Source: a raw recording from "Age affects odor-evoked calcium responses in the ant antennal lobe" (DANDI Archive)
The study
The authors image odour-evoked calcium signals in the antennal lobe of living clonal raider ants (Ooceraea biroi), two weeks (nurse-like) or two months old (forager-like), to ask whether odour coding differs with age. Ants received five general odorants, two alarm pheromones (3% or 48% in paraffin oil) or solvent alone.

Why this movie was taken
It is one trial of that collection, not chosen for what it shows. A 60-day-old worker (clonal line B, ie1-DsRed, ObirOrco-QF2, 15xQUAS-GCaMP6s) is given 48% 4-methyl-3-heptanol, an alarm pheromone, triggered from 2.4 to 7.4 s. GCaMP6s reports calcium in Orco-positive sensory axons in the glomeruli. Two-photon, right antennal lobe; up lateral, right anterior, though the picture may be rotated or mirrored. Top row: mean of 4 planes 25-70 µm deep; bottom: 4 planes 85-130 µm deep; other glomeruli are missed. Left: fluorescence, contrast fixed per row. Right: dF/F against the first 3 volumes (dark grey no change, brighter a rise, black a fall), smoothed. 40 volumes, 1.21 s apart, 0-47.18 s; 0.385 µm per pixel. Aligned in x and y only: depth shifts can cause flicker or lobe-wide bright and dark mottling, and bleaching slow dimming; neither was corrected.

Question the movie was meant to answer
Does calcium in the antennal lobe change around the pheromone stimulus, and if so where, when and in which direction, as distinct from motion or bleaching?

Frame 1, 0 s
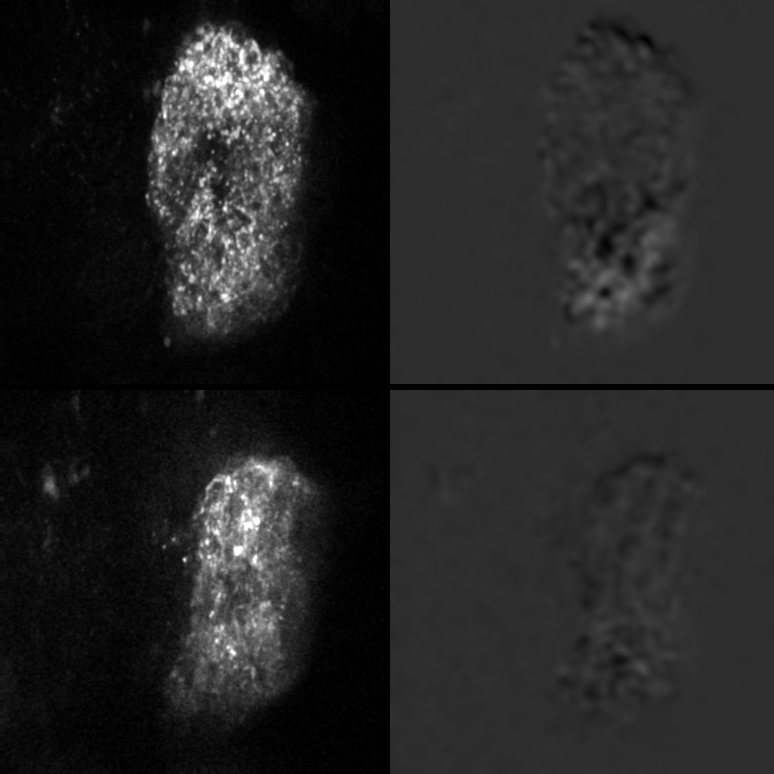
The antennal lobe is the ant's first olfactory relay. Each olfactory sensory neuron in the antenna sends an axon into it, and from other work, axons expressing the same receptor converge on a glomerulus, where they synapse onto projection neurons and local interneurons. Clonal raider ants have about 500 glomeruli. GCaMP6s here sits in Orco-positive sensory axons, so a rise would report calcium entering their terminals as spikes arrive, the step that drives transmitter release. The trial asks whether 4-methyl-3-heptanol, at high concentration, recruits a few glomeruli or many in this old worker, and whether any are suppressed.

No odour has been delivered yet, and the axons are at rest. Their terminals already fill the lobe with granular fluorescence, densest toward the lateral end in the shallow planes, with darker gaps probably holding unlabelled tissue. This brightness reflects sensor amount as well as resting calcium, so it does not rank activity. Against the baseline, most of the lobe is flat. The medial end of the shallow planes shows bright and dark patches side by side; spontaneous firing could contribute, but that fine-grained pairing, with a dark lateral rim, fits slight tissue movement better. A real response must exceed this and hold a glomerulus-sized shape.

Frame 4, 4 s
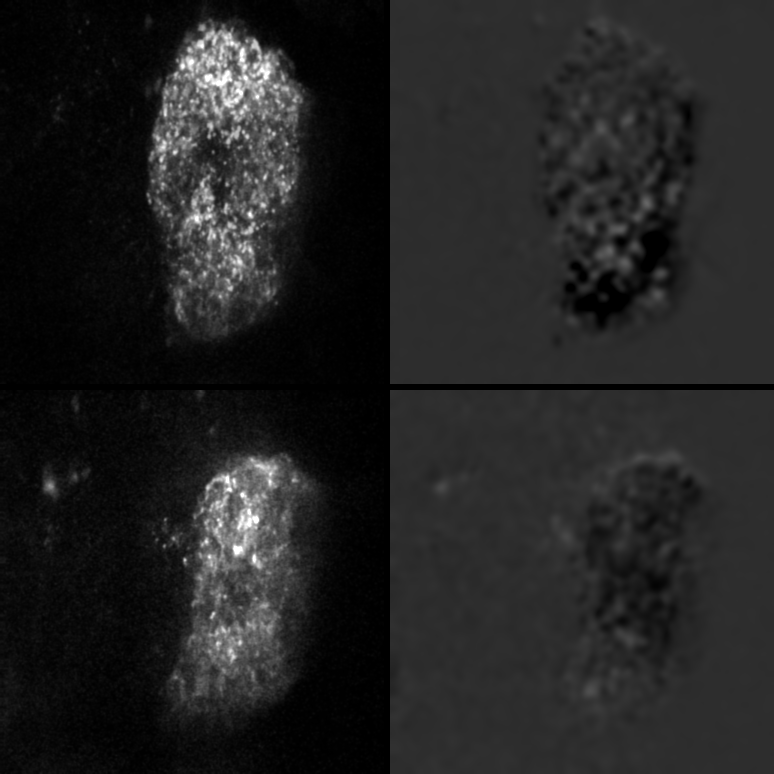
About a second into the odour trigger, the sensory axons show no clear glomerulus-sized calcium rise. Instead, GCaMP6s signal falls abruptly at the medial end and along the anterior margin of the shallow planes, and more weakly and diffusely through the lateral and middle deep planes. The pre-odour volumes had only faint mottling, so this is a sudden step, not gradual bleaching.

Tissue displacement explains most of it best: the shallow lobe's anteromedial outline draws inward and its granular terminals change pattern, as if different tissue had entered the planes. The timing suggests the ant moved, perhaps in response to the pheromone or the air stream, but its body is not visible.

Suppressed receptor firing or presynaptic inhibition by local interneurons could also lower terminal calcium, and may contribute to the deep dimming, but neither would reshape the lobe. Small bright specks among dark ones are not convincing activation. Odour travel and GCaMP6s rise time could still be delaying a response.

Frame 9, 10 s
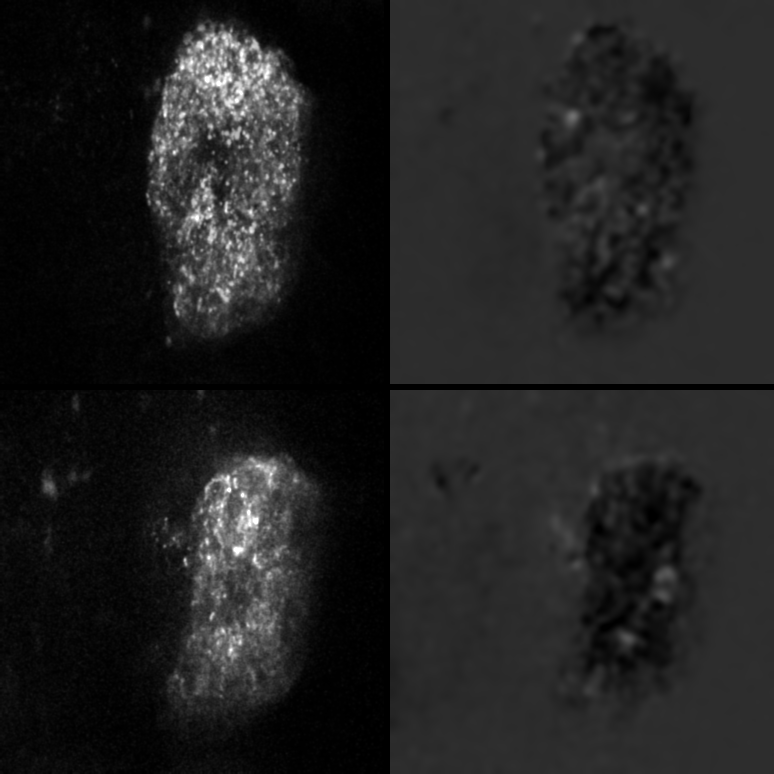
A few sensory axon terminals now appear to be taking up calcium against a dimming lobe. In the deep planes, a compact, faintly ring-shaped GCaMP6s rise emerges midway along the anterior margin at about 7 s and strengthens to 8-10 s, after the trigger has ended. Its glomerular size, about 8 by 13 µm, and its fixed place fit a pheromone-responsive glomerulus, with odour travel and lingering odour probably explaining the timing. A smaller rise, only 5-6 µm across, starts earlier near the posterolateral edge of the shallow planes: it is clear by 6 s, while the trigger is still on, and holds at roughly 22-28% through 10 s. It is less secure, because a patch that small could be one bright tuft of terminals shifting in depth; a rise in the medial deep lobe is weaker still. Earlier clonal raider ant work also found that alarm pheromones activate few glomeruli.

The medial loss at 4 s largely recovered within one volume, supporting movement over sustained inhibition. Deep signal is now falling broadly, to about 12% below baseline by 10 s. Bleaching or inhibition could contribute, but specks outside the lobe also turn from bright to dark, pointing partly to a depth shift, so suppression is unproven.

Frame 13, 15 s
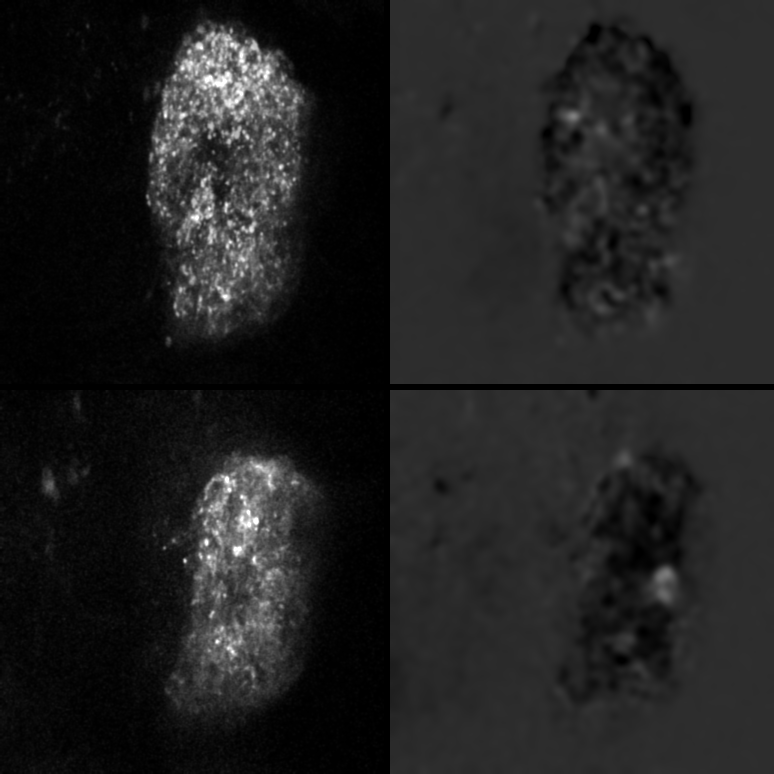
One glomerulus near the middle of the deep anterior margin keeps its sensory terminals loaded with calcium, more than 7 s after the trigger ended. Its GCaMP6s rise stays in place in every volume and fills in from a faint ring to a brighter, compact patch, averaging about 25% above baseline by 13-15 s. GCaMP6s typically decays over a second or so, so slow sensor decay alone would not sustain this; probably lingering pheromone or prolonged receptor firing keeps calcium entering. A lasting depth shift could contribute, but the patch survives volume-to-volume changes around it.

The small posterolateral shallow rise also persists and is about as strong, but it covers only about a third of the area, so tissue drift could imitate it more easily; it remains a candidate. The medial deep rise fades into the mottling.

Lobe-wide suppression remains unsupported: the shallow medial darkening deepens at 11 and 13 s but eases at 12 and 15 s, and specks outside the lobe also shift, implicating movement. The steadier deep dimming could include bleaching or inhibition.

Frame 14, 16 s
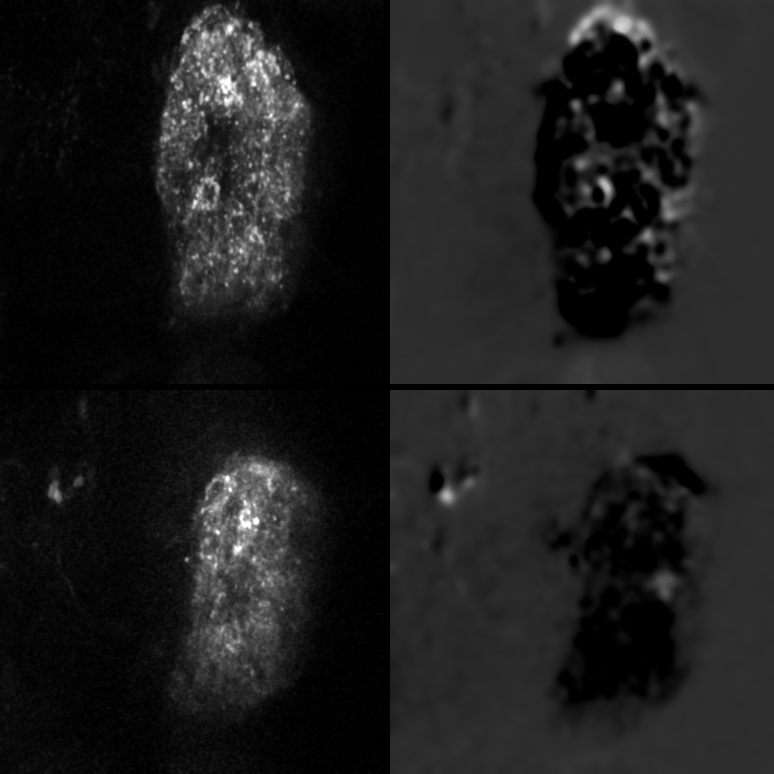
The whole antennal lobe is abruptly displaced within one volume, and this is mechanical rather than a burst of sensory signalling. In the shallow planes the lobe shifts toward its lateral and anterior sides: GCaMP6s signal appears beyond the old lateral edge and along the anterior margin, while the posterior rim and medial end go dark. Paired gain and loss at opposite edges is what moving tissue produces. A ring, probably the axon-rich rim of a glomerulus, also comes into clear view in the shallow middle, and labelled structures outside the lobe change shape, so depth changed too. The deep outline moves much less, suggesting that the brain tilted or the ant moved partway through the volume, perhaps by muscle contraction.

The deep anterior glomerulus still stands above its darkened surroundings, but weaker and less compact. Its drop cannot be read as calcium clearing while the planes are displaced. The posterolateral shallow candidate can no longer be followed, and the deeper dimming here is not evidence of inhibition.

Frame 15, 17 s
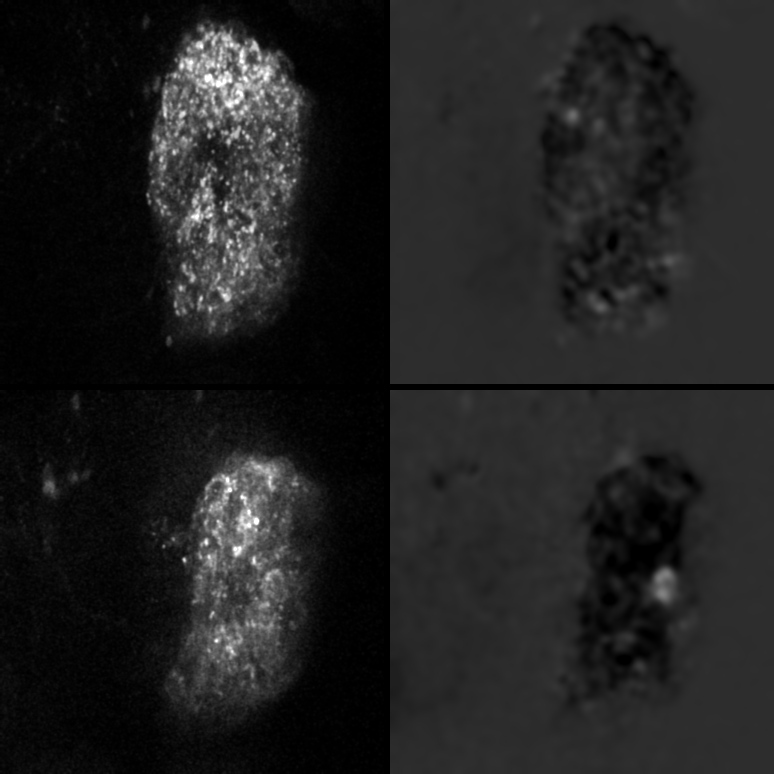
The antennal lobe springs back toward its earlier position within one volume, and the deep anterior glomerulus reappears with its calcium rise intact. Its sensory terminals now form a compact GCaMP6s patch, as bright as or brighter than before the jolt, matching a rounded glomerulus in the raw signal. The weakening at 16 s was therefore mostly displacement rather than calcium clearing. Elevated calcium about 10 s after the trigger ended probably reflects lingering pheromone or prolonged receptor firing.

The shallow lobe's opposing edge gains and losses vanish, as does its middle ring, confirming that these came from tissue passing through the planes. The small posterolateral rise can be followed again in its old place, which strengthens it as a second, weaker candidate. Medial mottling shows that realignment is incomplete.

Most other deep terminals stay dim while the shallow ones sit closer to baseline. A residual depth offset, bleaching or inhibition could each contribute, so suppression remains unproven.

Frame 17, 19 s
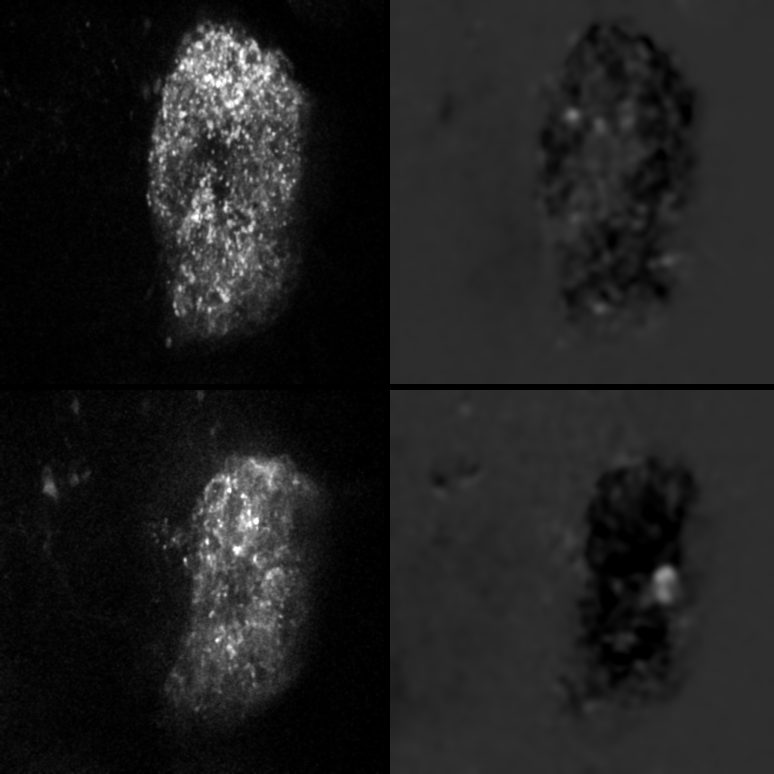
The deep anterior glomerulus holds its calcium rise while the tissue around it darkens further. Its terminals average about 30% above baseline from 17 to 19 s, so the response is on a plateau 12 s after the trigger ended, neither spreading to neighbours nor clearly decaying. Such selectivity fits one receptor class still being driven, probably by lingering pheromone. The small posterolateral shallow rise also stays in place through all three volumes and is slightly clearer, so it remains a plausible weaker responder.

The shallow medial end darkens at 18 s and partly recovers at 19 s, while a faint ring in the shallow middle, hinted at before the 16 s jolt, shows again at 18 s. It lies where the ring exposed by that jolt would sit once the tissue returned, so it is probably the rim of the same glomerulus moving slightly in depth. The deep lobe also darkens at 18 s but stays dark at 19 s, a step too quick for bleaching alone. Inhibition is possible, but dark specks persist outside the lobe, so a depth offset remains at least as likely.

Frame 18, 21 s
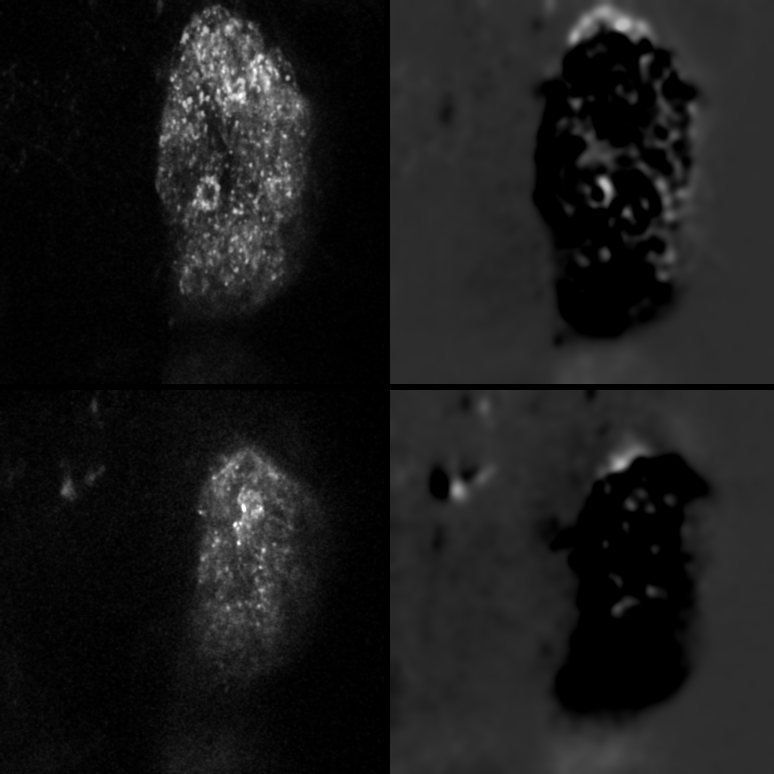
The antennal lobe is displaced again within one volume, and now at both depths, so this is tissue movement rather than a collapse of sensory firing. The shallow planes move by almost the same amount and direction as at 16 s, roughly 4-5 µm laterally and anteriorly, but this time the deep planes go with them. GCaMP6s appears beyond the old lateral edge in both sets of planes, while the medial end and the posterior shallow rim go dark. Labelled specks outside the lobe show the same paired loss and gain. The ring of terminals seen at 16 s stands out again in the shallow middle, and another comes into view in the lateral deep lobe; the deep outline also narrows and dims medially, so depth changed too. A movement that repeats this closely fits a stereotyped muscle contraction, though a haemolymph pressure change could also do it; whether the pheromone provoked it cannot be told.

The deep anterior glomerulus is no longer distinguishable, leaving only small bright fragments nearby. Its terminals have probably left the imaged planes, so this is not evidence that calcium cleared. The posterolateral shallow candidate is lost too. The near-total darkening cannot be read as inhibition.

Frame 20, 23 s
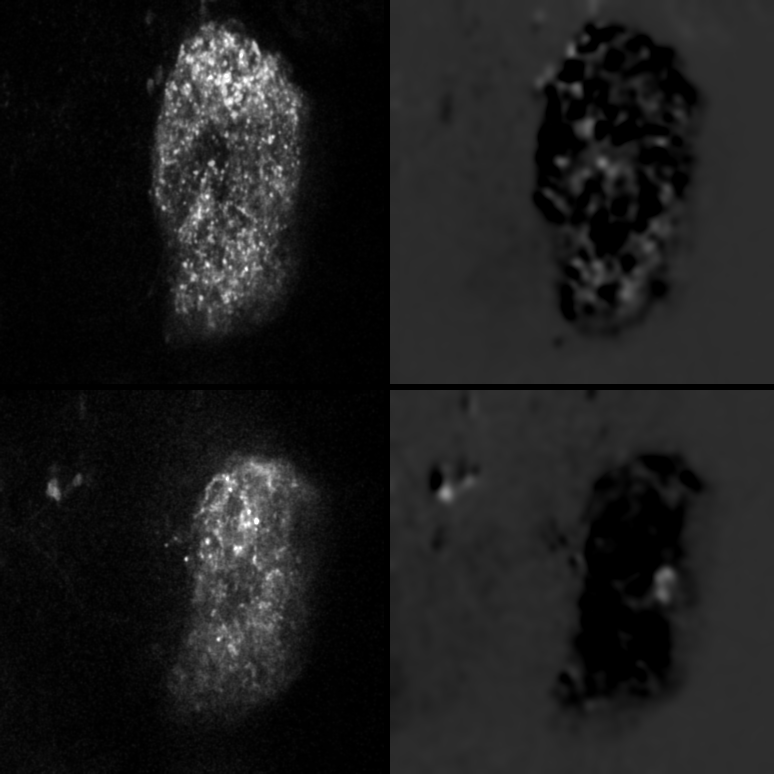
The antennal lobe stays displaced through 22 s, then swings most of the way back within one volume at 23 s, and the responding deep glomerulus returns with it. Its sensory terminals again form a compact GCaMP6s patch midway along the anterior margin, while nearly all the surrounding deep tissue reads below baseline. Its loss at 21 s was therefore mainly displacement, and its calcium probably remains raised more than 15 s after the trigger ended. Lingering pheromone or prolonged receptor firing could sustain that, but imperfect realignment makes its strength unreliable.

The shallow ring is gone by 22 s, while the lobe is still displaced and shifted further anteriorly, so tissue kept sliding through the planes; the ring was anatomy rather than activation. At 23 s the medial end refills and the lateral edge gain fades, leaving coarse mottling in which the posterolateral candidate cannot be securely identified. Shifted specks outside the deep lobe show a residual offset, so its persistent darkening still does not establish inhibition.

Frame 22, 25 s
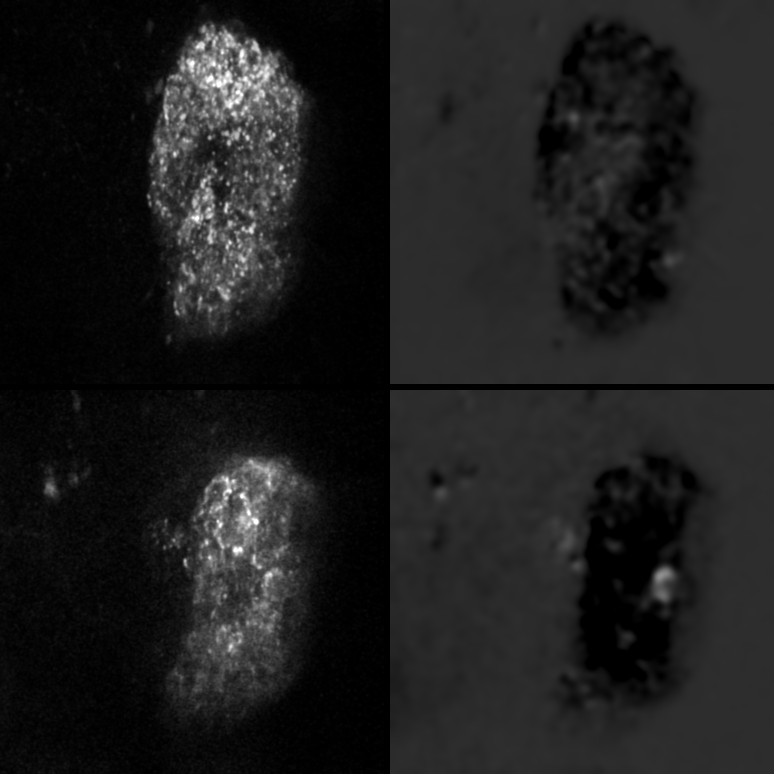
The antennal lobe settles over these two volumes, and one deep glomerulus remains the only secure responder. Its sensory terminals keep a compact, rounded GCaMP6s patch midway along the anterior margin, and it recovers from about 14% above baseline at 23 s to 26% at 25 s as the tissue realigns, close to its level before the jolt. Its calcium is therefore still raised about 18 s after the trigger ended, probably because lingering pheromone keeps driving its receptor neurons.

The coarse shallow mottling fades at 24 s and more so at 25 s, leaving uneven dimming that is strongest anteromedially; those earlier gains were displacement, not activation. At 25 s a faint spot returns at the old posterolateral site, standing above its darkened surroundings but barely above baseline, beside a deepening patch of loss. That pairing suits a small depth offset as well as lingering calcium.

The deep lobe stays dark at 24 s, even as the paired gain and loss in specks outside it nearly vanishes. It was already dim before the jolt, but both depths have settled at a lower level since, a step that a lasting depth offset explains better than steady bleaching. The puncta beside the posterior deep margin reappear at 25 s, brighter than at the start, so depth is still shifting and suppression remains unproven.

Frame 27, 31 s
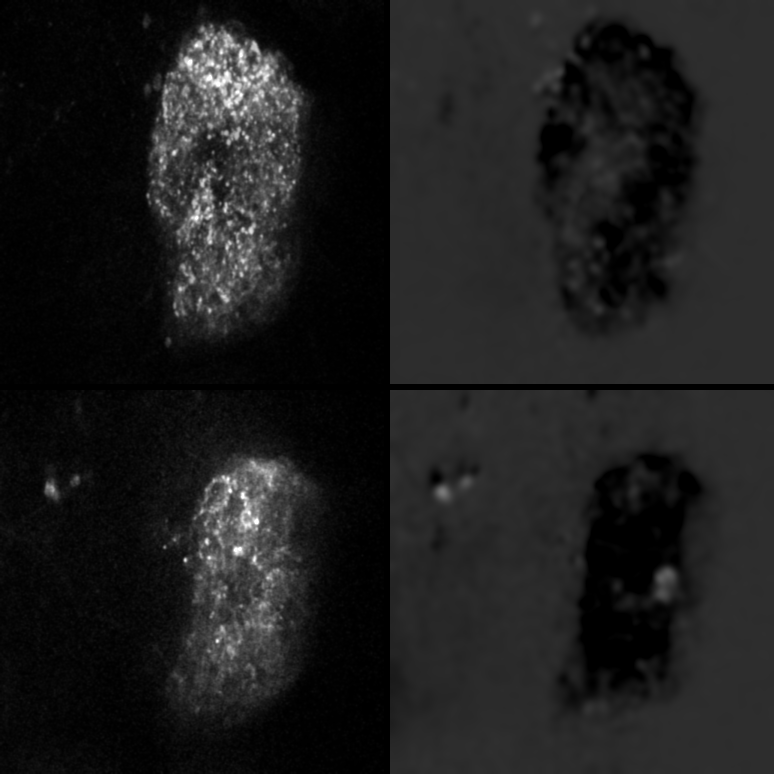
The responding deep glomerulus may be starting to lose calcium, while remaining the only secure activation. Its GCaMP6s patch stays fixed midway along the anterior margin and is still about 25% above baseline at 28 s, then drops to about half that by 31 s while keeping its shape. Fading pheromone or receptor adaptation would lower calcium entry this gradually, but a small depth drift could too. It still stands above baseline almost 24 s after the trigger ended, so the decline is slow.

The surrounding deep lobe stays below baseline even with its outline steady, but its raw signal is now almost flat, at a little over three-quarters of its starting level. Steady bleaching alone would have kept lowering it, so the earlier drop around the jolt looks more like a lasting depth offset, although inhibition is not excluded.

In the shallow planes, a compact loss beside the posterior margin persists throughout, perhaps a suppressed glomerulus but equally a displaced bright one. The coarse mottling at 27 s vanishes by 28 s, so it was movement. The puncta beside the posterior deep margin fade and outside specks brighten by 31 s, indicating continuing tissue shift.

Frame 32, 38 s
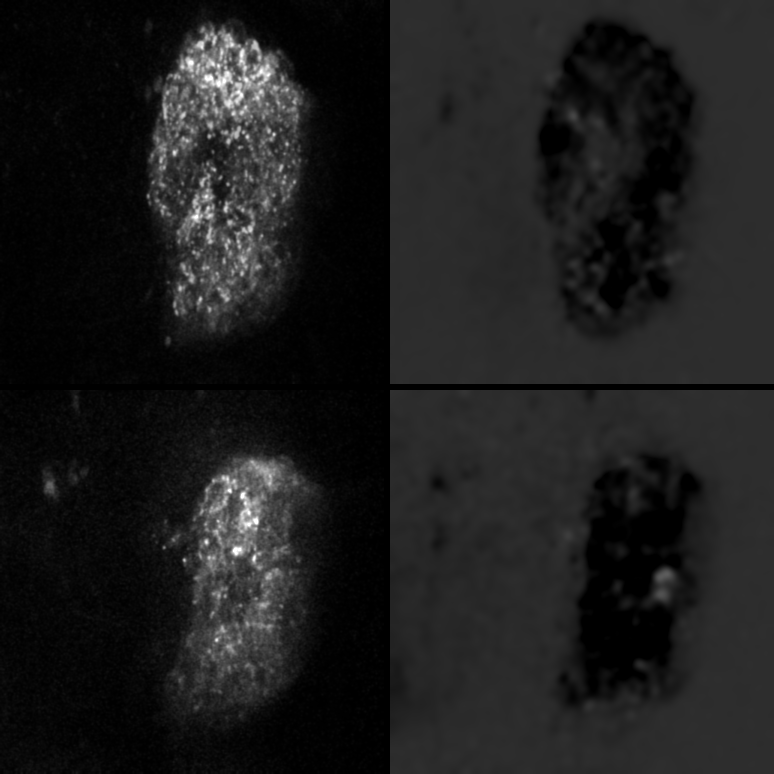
The responding deep glomerulus still holds calcium about 30 s after the trigger ended, though its response is probably waning. Its GCaMP6s patch stays fixed midway along the anterior margin, changes little through 34 s, then looks slightly dimmer and less compact by 38 s. Slowly clearing pheromone or receptor adaptation could produce this, but the tissue shifts after 34 s make the decline uncertain. No other glomerulus shows a secure rise.

Labelled specks outside the deep lobe lose their gain abruptly at 35 s, partly regain it at 36 s and fall below baseline by 38 s, so small movements continue. The shallow medial end darkens at 36 s and largely recovers by 38 s, again displacement rather than inhibition.

Most deep terminals remain dim throughout these reversals. Motion from one volume to the next therefore explains that loss poorly, leaving bleaching, a lasting depth offset or inhibition. The compact posterior shallow loss also persists, but its cause remains unresolved.

